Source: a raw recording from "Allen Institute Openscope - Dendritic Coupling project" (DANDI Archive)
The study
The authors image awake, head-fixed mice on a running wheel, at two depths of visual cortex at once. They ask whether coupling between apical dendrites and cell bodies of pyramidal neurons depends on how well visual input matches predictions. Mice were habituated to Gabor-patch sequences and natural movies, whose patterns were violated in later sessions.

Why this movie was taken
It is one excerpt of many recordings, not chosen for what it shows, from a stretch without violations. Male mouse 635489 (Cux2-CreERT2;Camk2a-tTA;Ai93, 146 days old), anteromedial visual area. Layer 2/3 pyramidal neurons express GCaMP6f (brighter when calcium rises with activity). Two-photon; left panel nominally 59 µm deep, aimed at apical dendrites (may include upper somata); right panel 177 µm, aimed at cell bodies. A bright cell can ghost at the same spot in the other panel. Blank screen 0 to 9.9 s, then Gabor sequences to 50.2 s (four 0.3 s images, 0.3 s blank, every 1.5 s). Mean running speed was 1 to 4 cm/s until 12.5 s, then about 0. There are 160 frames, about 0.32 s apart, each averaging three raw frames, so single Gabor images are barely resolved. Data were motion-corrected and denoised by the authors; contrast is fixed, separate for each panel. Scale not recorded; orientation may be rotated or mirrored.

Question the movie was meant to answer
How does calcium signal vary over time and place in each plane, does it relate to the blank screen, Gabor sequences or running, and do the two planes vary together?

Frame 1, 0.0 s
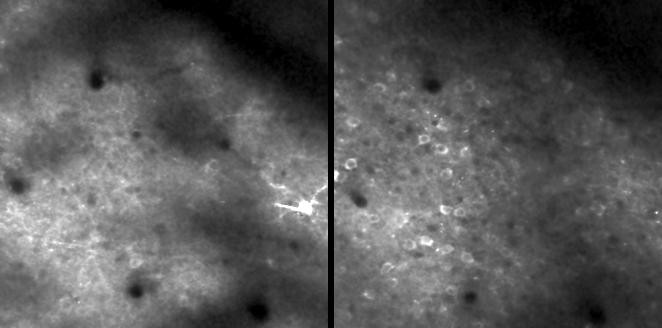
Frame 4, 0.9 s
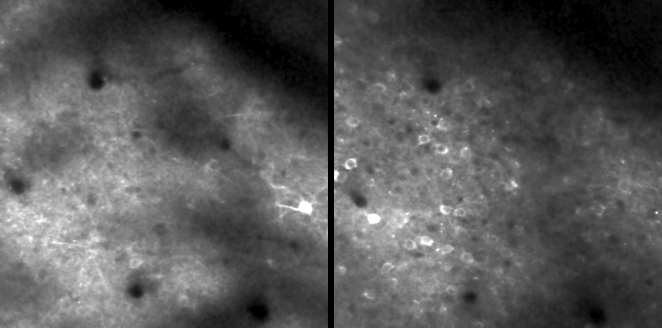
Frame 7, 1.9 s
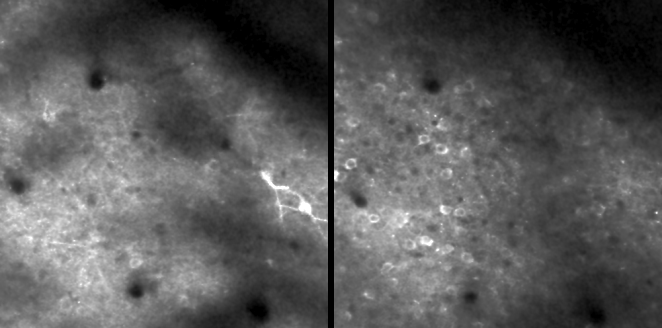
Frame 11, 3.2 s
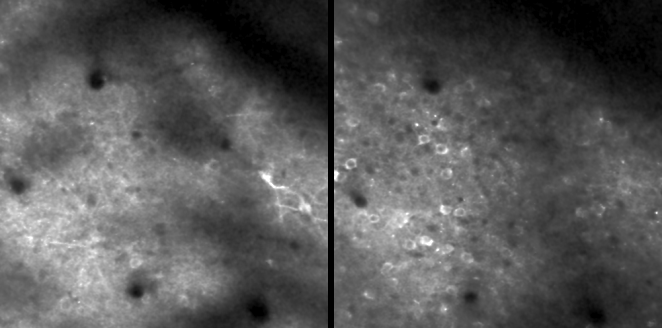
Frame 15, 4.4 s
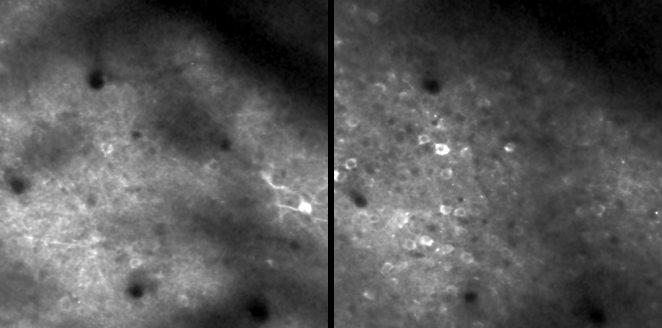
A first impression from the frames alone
Processes around one soma are out of step from second to second but share the same active epochs. Seen: the outlying process (1.9 s), oblique beaded branch (5.7 to 6.0 s) and opposite-side branch (7.6 s) all light strongly in the first 8 s, mostly out of step with each other. The neighbourhood then has only weaker or brief flares until about 40 s, when oblique, adjoining and outlying processes become strong again through 48 s. The notes favour crossing dendrites of different cells. Inference: independent cells would not be expected to share the same active and quiet epochs in one small territory. Possible causes are a local input hotspot, shared slow modulation, or one cell with branch-level events.

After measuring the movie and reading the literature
Crossing dendrites, with no private activity schedule
Processes that flicker out of step around one bright cell in mouse visual cortex look like crossing dendrites of a few different cells, and their apparent shared busy and quiet periods were not shown to exceed what distant parts of the same field do in this 50-second clip.

What cannot be tested comes first: no 3D reconstruction or parent soma is available for most processes here, so which dendrite belongs to which cell is inferred. The clip is also 480 of 37,412 raw frames, too short for 10 s-scale correlations to mean much.

The out-of-step flares at the right edge of the shallow plane are real. A thick trunk peaks at 2.2 s, a straight oblique dendrite at 6.0 s and later, and the bright soma's own two processes rise together at 0, about 7.5 and 11.7 s. Of 12 local events, 11 occurred without any other tree at half its maximum. Over two days, none of 5 trunk events included the oblique dendrite and none of 6 oblique events included the trunk. With background removed, pieces of the trunk and of the oblique dendrite correlate at 0.84 and 0.82 within themselves and at -0.20 with each other. Without removal, cross-tree values after 8 s are 0.27 to 0.65, so much of the fast signal is shared background.

Crossing dendrites of at least three cells, plus a second soma, is the simplest reading. One measurement weakens it: the next day the bright soma rises a little with every tree, at most 0.14 in raw units. Light from processes passing over it could do this, but so could coupling. The Y-shaped branch seen that day joins the trunk in 2 of 5 events and is not counted as another cell.

Shared active and quiet epochs are not supported. The trunk has one large event. The oblique dendrite fires at 32.5 s and the second soma at 18.0 and 28.1 s, in the supposed quiet time. Slow correlation in the clip is about the same near and far (0.43 and 0.34), and near zero at both once the plane-wide signal is removed. The three chosen trees average 0.73, as one in ten distant triplets do; with the second soma, 0.06. The trunk-oblique slow correlation is -0.01 the next day. Against this, the site's early peak is larger than elsewhere, and next-day close pairs keep a residual slow correlation of 0.36 (n=20).

Regions outside the site decline from 0.10 to 0.015 and recover to 0.040. The decline follows the end of the blank screen and slow running; cause untested.

Projection matters: an optical section a few micrometres thick (established knowledge) can make crossing dendrites look joined. Averaging three frames and denoising blur event order within about 0.3 s and may share signal between neighbouring frames, but cannot create flares seconds apart. Excerpting could by itself create two apparent epochs. Saturation hides the soma's timing in most of 0 to 13 s; small axial drift remains possible.

The nearest paper opened already warns that other cells' dendrites mimic local events (PMC6974354). Nothing new is left beyond an example.

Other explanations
One cell with branch-level events (about 8%): for, processes meet in projection and soma A rises weakly with all trees the next day; against, B-C 0 of 11 events shared, B has its own thick trunk, C crosses with only a short spur by soma A at 40.1 s.
Local input hotspot with its own schedule (about 5%): for, A-B-C slow r 0.73, a larger early peak at the site, and next-day pairs at 15-30 px with same-tree pairs excluded keep residual slow r 0.36 (n=20); against, the main movie gives -0.16 for the same measure (n=54), D runs opposite, and B-C is -0.01 the next day.
Focus change (about 4%): against, odd-frame against even-frame templates give 0.951-0.962 between epochs on the left and 0.925-0.942 just below the site. For: same-epoch values are 1.0 (inflated by denoising across neighbouring frames, inference), and 0-8 s is the least similar epoch on the left, so small axial drift is not excluded.
Crosstalk from the deep plane (under 3%): right-panel slopes at the same spots are 0.03-0.13, the size of a ghost from the shallow plane.

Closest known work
Nearest: PMC6974354 (opened, passages). Sparse layer 5 cells in V1: sibling branches correlate at 0.92, about 3% of events are branch-specific, and contamination from other cells' dendrites is named as a source of false local events; running and visual stimulation raise tuft signals. Same logic; differs in layer, area, sparse labelling and reconstruction. What is left as new: nothing beyond one more example.
PMC6821494 (opened, passages): in motor cortex, dendritic events not coincident with global events are rare and rarer in layer 2/3 than layer 5 tufts; it does show branch-specific persistence in a layer 2/3 cell, which is relevant to the one-cell rival.
PMC5519560 (opened, abstract passage): neuropil modulation coherent over at least 200 um; aggregate neuropil, not single dendrites.
PMC10860604, PMC10192216 (opened, passages): same line and depths, dendrites extracted as discontinuous components.

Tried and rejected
ROI run with NaN values, redone; failed NMF call, redone in a check, where saturation split soma A over several components.
Slow circular-shift p values are weak for want of independent samples.
Distance curves of the other clips: the next-day and day-160 curves show higher slow correlation at 15-30 px (0.60 and 0.36) than at 150-400 px (0.44 and 0.01). With same-tree pairs excluded, day 160 becomes 0.06 against -0.01, but the next day stays 0.53 against 0.24, so it does not support the absence of a local excess in every clip.
Next-day A right (cropped edge) and C-D (0.69 after correction, D silent, adjoining masks) were not used.
Withdrawn from the first draft: the count of 'probably five cells', because E is co-active with B in 2 of 5 events; and the statement that B and C fire while soma A is unresponsive.

